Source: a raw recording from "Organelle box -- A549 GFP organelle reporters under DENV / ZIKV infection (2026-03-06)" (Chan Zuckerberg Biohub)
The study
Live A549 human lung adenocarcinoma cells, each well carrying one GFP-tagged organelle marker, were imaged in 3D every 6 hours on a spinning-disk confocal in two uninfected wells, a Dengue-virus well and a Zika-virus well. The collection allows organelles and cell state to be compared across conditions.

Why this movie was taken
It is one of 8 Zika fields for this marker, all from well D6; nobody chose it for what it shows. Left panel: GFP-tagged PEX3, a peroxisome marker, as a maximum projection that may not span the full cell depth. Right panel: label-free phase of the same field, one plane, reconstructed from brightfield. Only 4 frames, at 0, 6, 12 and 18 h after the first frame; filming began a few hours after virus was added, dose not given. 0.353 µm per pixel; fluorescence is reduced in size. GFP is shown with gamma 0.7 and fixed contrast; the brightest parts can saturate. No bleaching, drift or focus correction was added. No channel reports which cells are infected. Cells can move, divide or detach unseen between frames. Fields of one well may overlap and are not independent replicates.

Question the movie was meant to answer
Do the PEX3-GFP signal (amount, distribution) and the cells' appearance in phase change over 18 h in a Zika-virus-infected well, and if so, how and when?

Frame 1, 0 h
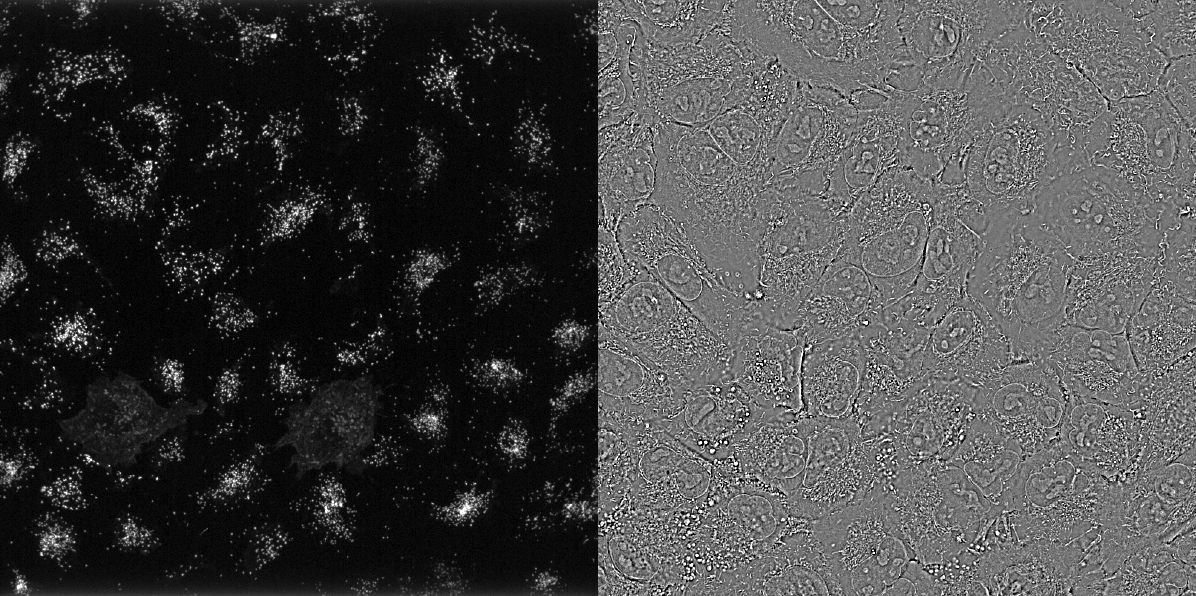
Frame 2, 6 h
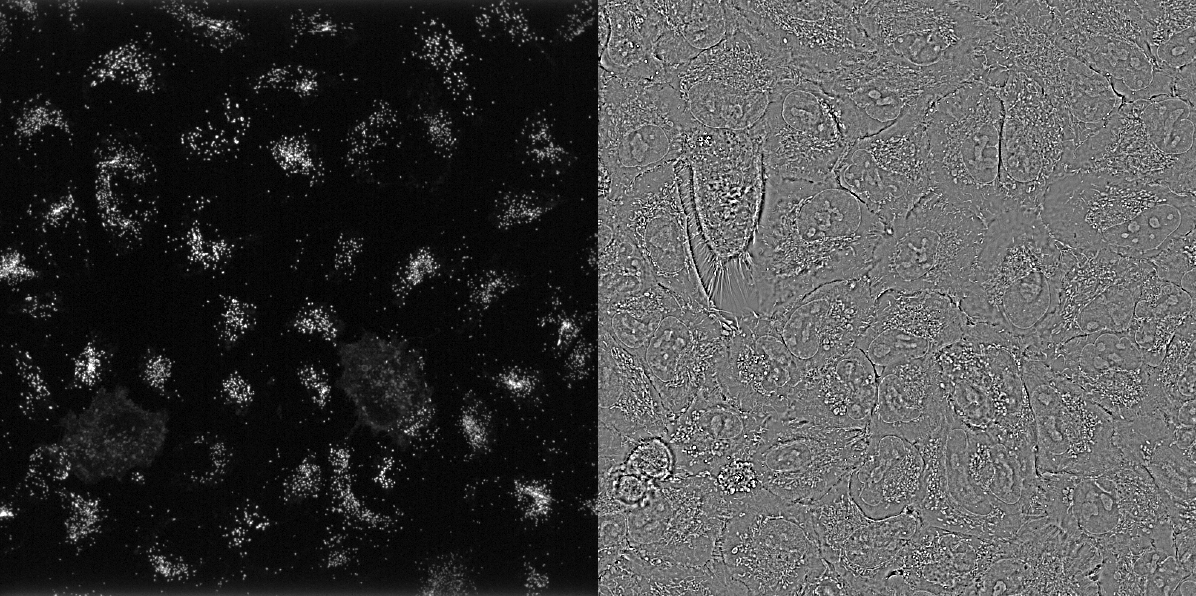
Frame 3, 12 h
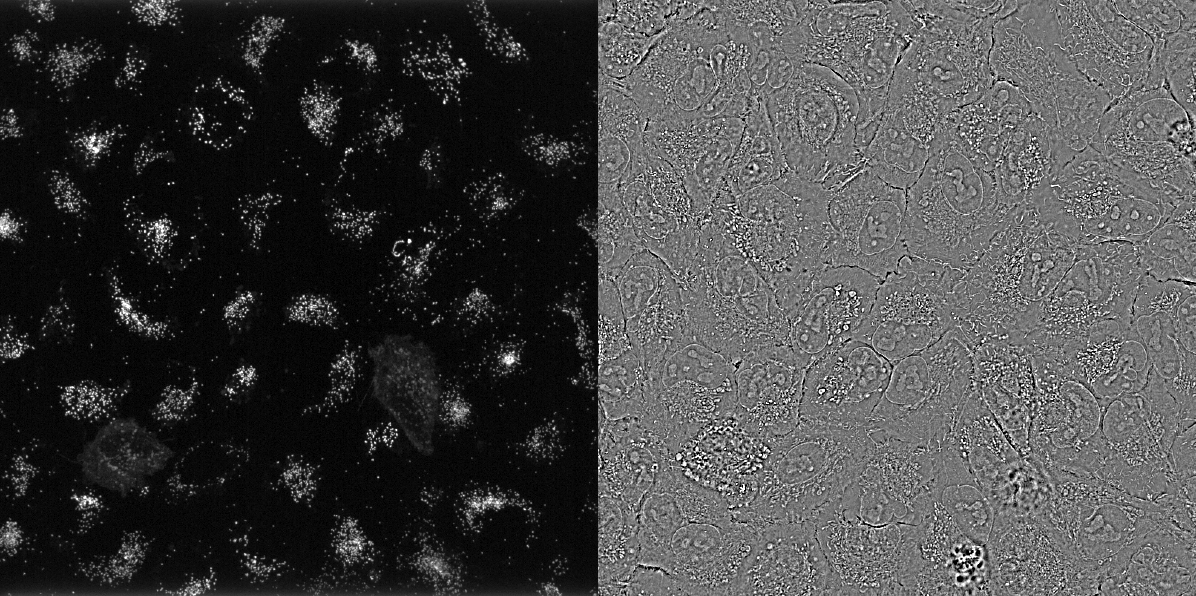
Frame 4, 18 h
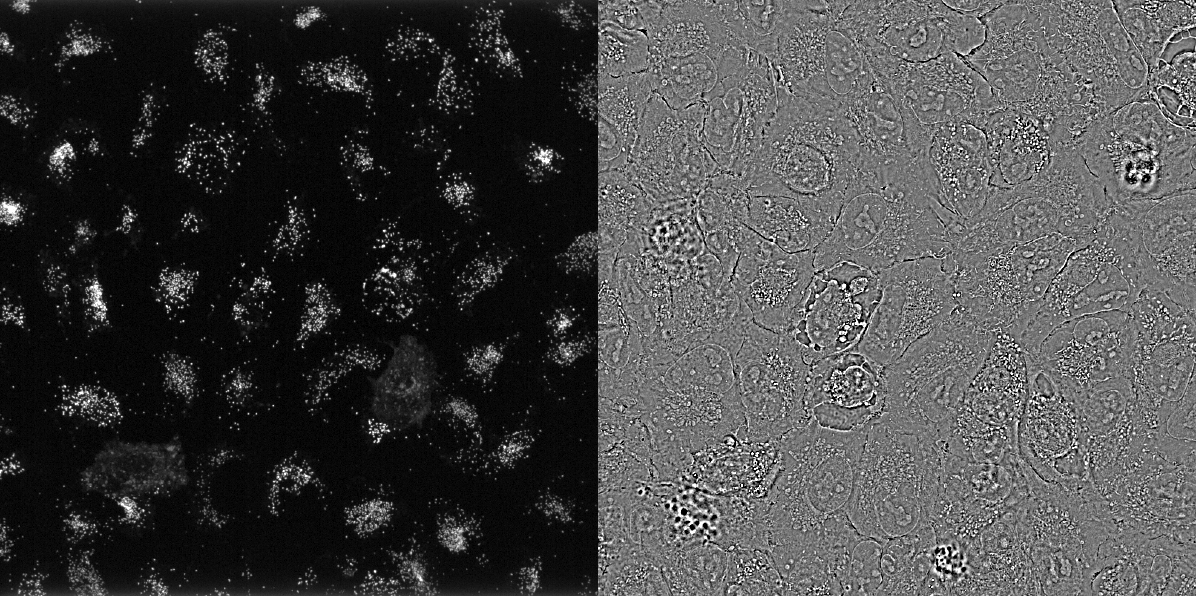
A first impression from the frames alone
Neighbouring cells compact their nucleus and organelles inside a nearly unchanged outline, with large clear compartments between, while peroxisomes stay punctate. At 18 h both cells hold a thick-edged central mass separated from the cell border by large clear spaces. Coarse vesicles in what is probably the same pair at 12 h suggest that vesicles enlarged or fused. The PEX3 puncta remain discrete but more scattered, and each cell carries about a quarter less signal than before. In other cells, Zika drives ER-derived vacuolation and paraptosis-like death. Rival readings are lysosomal or macropinocytic vacuoles, cortical detachment, and a cell-in-cell (entotic) arrangement, since a compact body inside a clear space inside another outline also fits that. Adjacency could mean local viral spread, sister-cell fate or chance. Similar cells were noted in two other Zika fields and not recognised in three uninfected ones, but infected cells are unmarked.

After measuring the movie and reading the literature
Two cells gain large clear spaces by 18 h
Between 12 and 18 hours, two of two tracked neighbouring lung cells in a Zika-exposed well came to have a compact core of nucleus and organelles surrounded by large clear spaces, which resembles damage already described for Zika in other cell types, but whether these cells were infected, and whether the spaces lie inside them, was not tested.

The tests that would settle this (viral antigen, membrane and ER markers, 3D nuclei, blind scoring at matched density) cannot be run on these files. One automatic count was run and did not separate Zika from uninfected fields; it also marked ordinary structures, so it settles nothing.

What is seen is one pair of cells. At 12 h both are flat, with ordinary nuclei and coarse bright granules. At 18 h, in 2 of 2, a thick-edged core of nucleus and organelles is separated from the outer line by large clear compartments. Identity across six hours is inferred from position. Outlines are 10% and 16% smaller by hand tracing.

Peroxisome puncta stay discrete and more spread in 2 of 2 cells (radius 4.9 to 8.3 and 4.7 to 6.3 um), without control cells measured. The claimed quarter loss of signal holds in 1 of 2: -27% in the lower cell, +17% or -3% in the upper depending on mask.

Could imaging have produced it? Neighbours in the same frame are sharp, so focus or splicing is unlikely. But phase is one high-passed plane, so 'clear' is not measured density and hidden cells or nuclei are possible; GFP is a gamma-scaled, clipped maximum projection that mixes depths and may miss some.

The spaces could be inside the cells or left by retraction. Fine texture in two compartments is about 12, against 2.1-5.0 in bare gaps. This argues against a wholly bare hole, but rim ringing or a neighbour's thin sheet could mimic it. I put intracellular vacuolation at 55%, retraction or detachment at 28%, cell-in-cell at 12%, other at 5%.

Whether Zika is the cause is untested. Weaker look-alikes occur in 2 of 2 further Zika fields; no clear one in two uninfected and one Dengue field. Against this, one uninfected cell is ambiguous, one Zika look-alike is already present at 6 h, reading was unblinded, there is one Zika well, and controls are less crowded. I give 35% that infection of these cells caused it.

No paper accompanies the record. The nearest opened paper reports paraptosis-like vacuolation in Zika-infected myoblasts; neural progenitors show it too. In A549, passages read describe apoptosis and caged replication vesicles. What remains new is at most the live appearance in A549, for one pair of cells of unknown infection state.

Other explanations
1. Retraction or cortical detachment, the outer line being formed by neighbours and the space by medium or a neighbour's thin sheet: about 28%. For: thick bright edge of the core, spoke-like septa that could be retraction fibres, dead granular bodies nearby, outlines 10-16% smaller. Against: texture above bare gaps in 2 of 2 compartments; a neighbour's sheet would give the same texture, so not excluded.
2. Cell-in-cell (entosis): about 12%. For: compact body in a clear space inside another outline, clearest in the lower cell; the 6-h ZIKV_5 look-alike. Against: two cells before and two after, one nucleus-like region each, no engulfment seen. One plane cannot exclude hidden nuclei.
3. Other, including reconstruction or focus artefact: about 5%; neighbours in the frame are sharp and ordinary.
Within vacuolation, ER, lysosomal and macropinocytic origin cannot be told apart. Crowding or general stress as trigger remains open, since controls are less confluent. Adjacency: spread, sisters and chance cannot be separated.

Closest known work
Nearest opened: PMC7508361, vacuolation with ER development in Zika-infected human myoblasts at 48 h, TUNEL-negative, called paraptosis-like. Same: large-scale vacuolation in Zika-exposed cells. Differs: myoblasts, electron microscopy, infection known.
PMC9555206 (opened): more vacuoles in Zika-infected neural progenitors at 72 h by electron microscopy; summarises Monel et al. 2017.
Monel et al. 2017 EMBO J, PMC5470047 (tried, not readable): cited by the two above for massive vacuolation and paraptosis-like death, in HeLa cells, fibroblasts and astrocytes.
PMC7349056 (opened): Zika in A549; shrinkage and blebbing in RIG-I-knockout cells, wild type protected at low dose; cites A549 apoptosis at 48 h at high dose. Same line; no vacuolation in the passages read.
PMC13288479 (opened): Zika in A549 gathers replication vesicles beside the nucleus within a microtubule cage; no clear compartments in the passages read.
PMC6678468 (opened): Zika depletes peroxisomes in fetal astrocytes; here signal falls in 1 of 2 cells.
PMC7697661 (not opened; abstract): vacuoles and death in infected neural progenitors.
Left as new: at most, the live phase appearance in A549 with peroxisome positions.

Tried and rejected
An automatic finder of smooth bright-walled areas gave 18-h counts of 26, 17 and 39 (Zika), 30 and 4 (uninfected), 8 (Dengue): no separation. It also marked nuclei and lamellae, so it neither supports nor refutes frequency. Ellipse GFP masks and rectangular texture boxes caught rims or neighbours and were replaced by polygons; both are reported. Edge-cell and ZIKV_8 texture patches (91 and 49 px) were too small to use. Only three of eight Zika fields were opened, all from one well, so prevalence is untested. Frames 1-3 of other movies were read at lower zoom than frame 4.

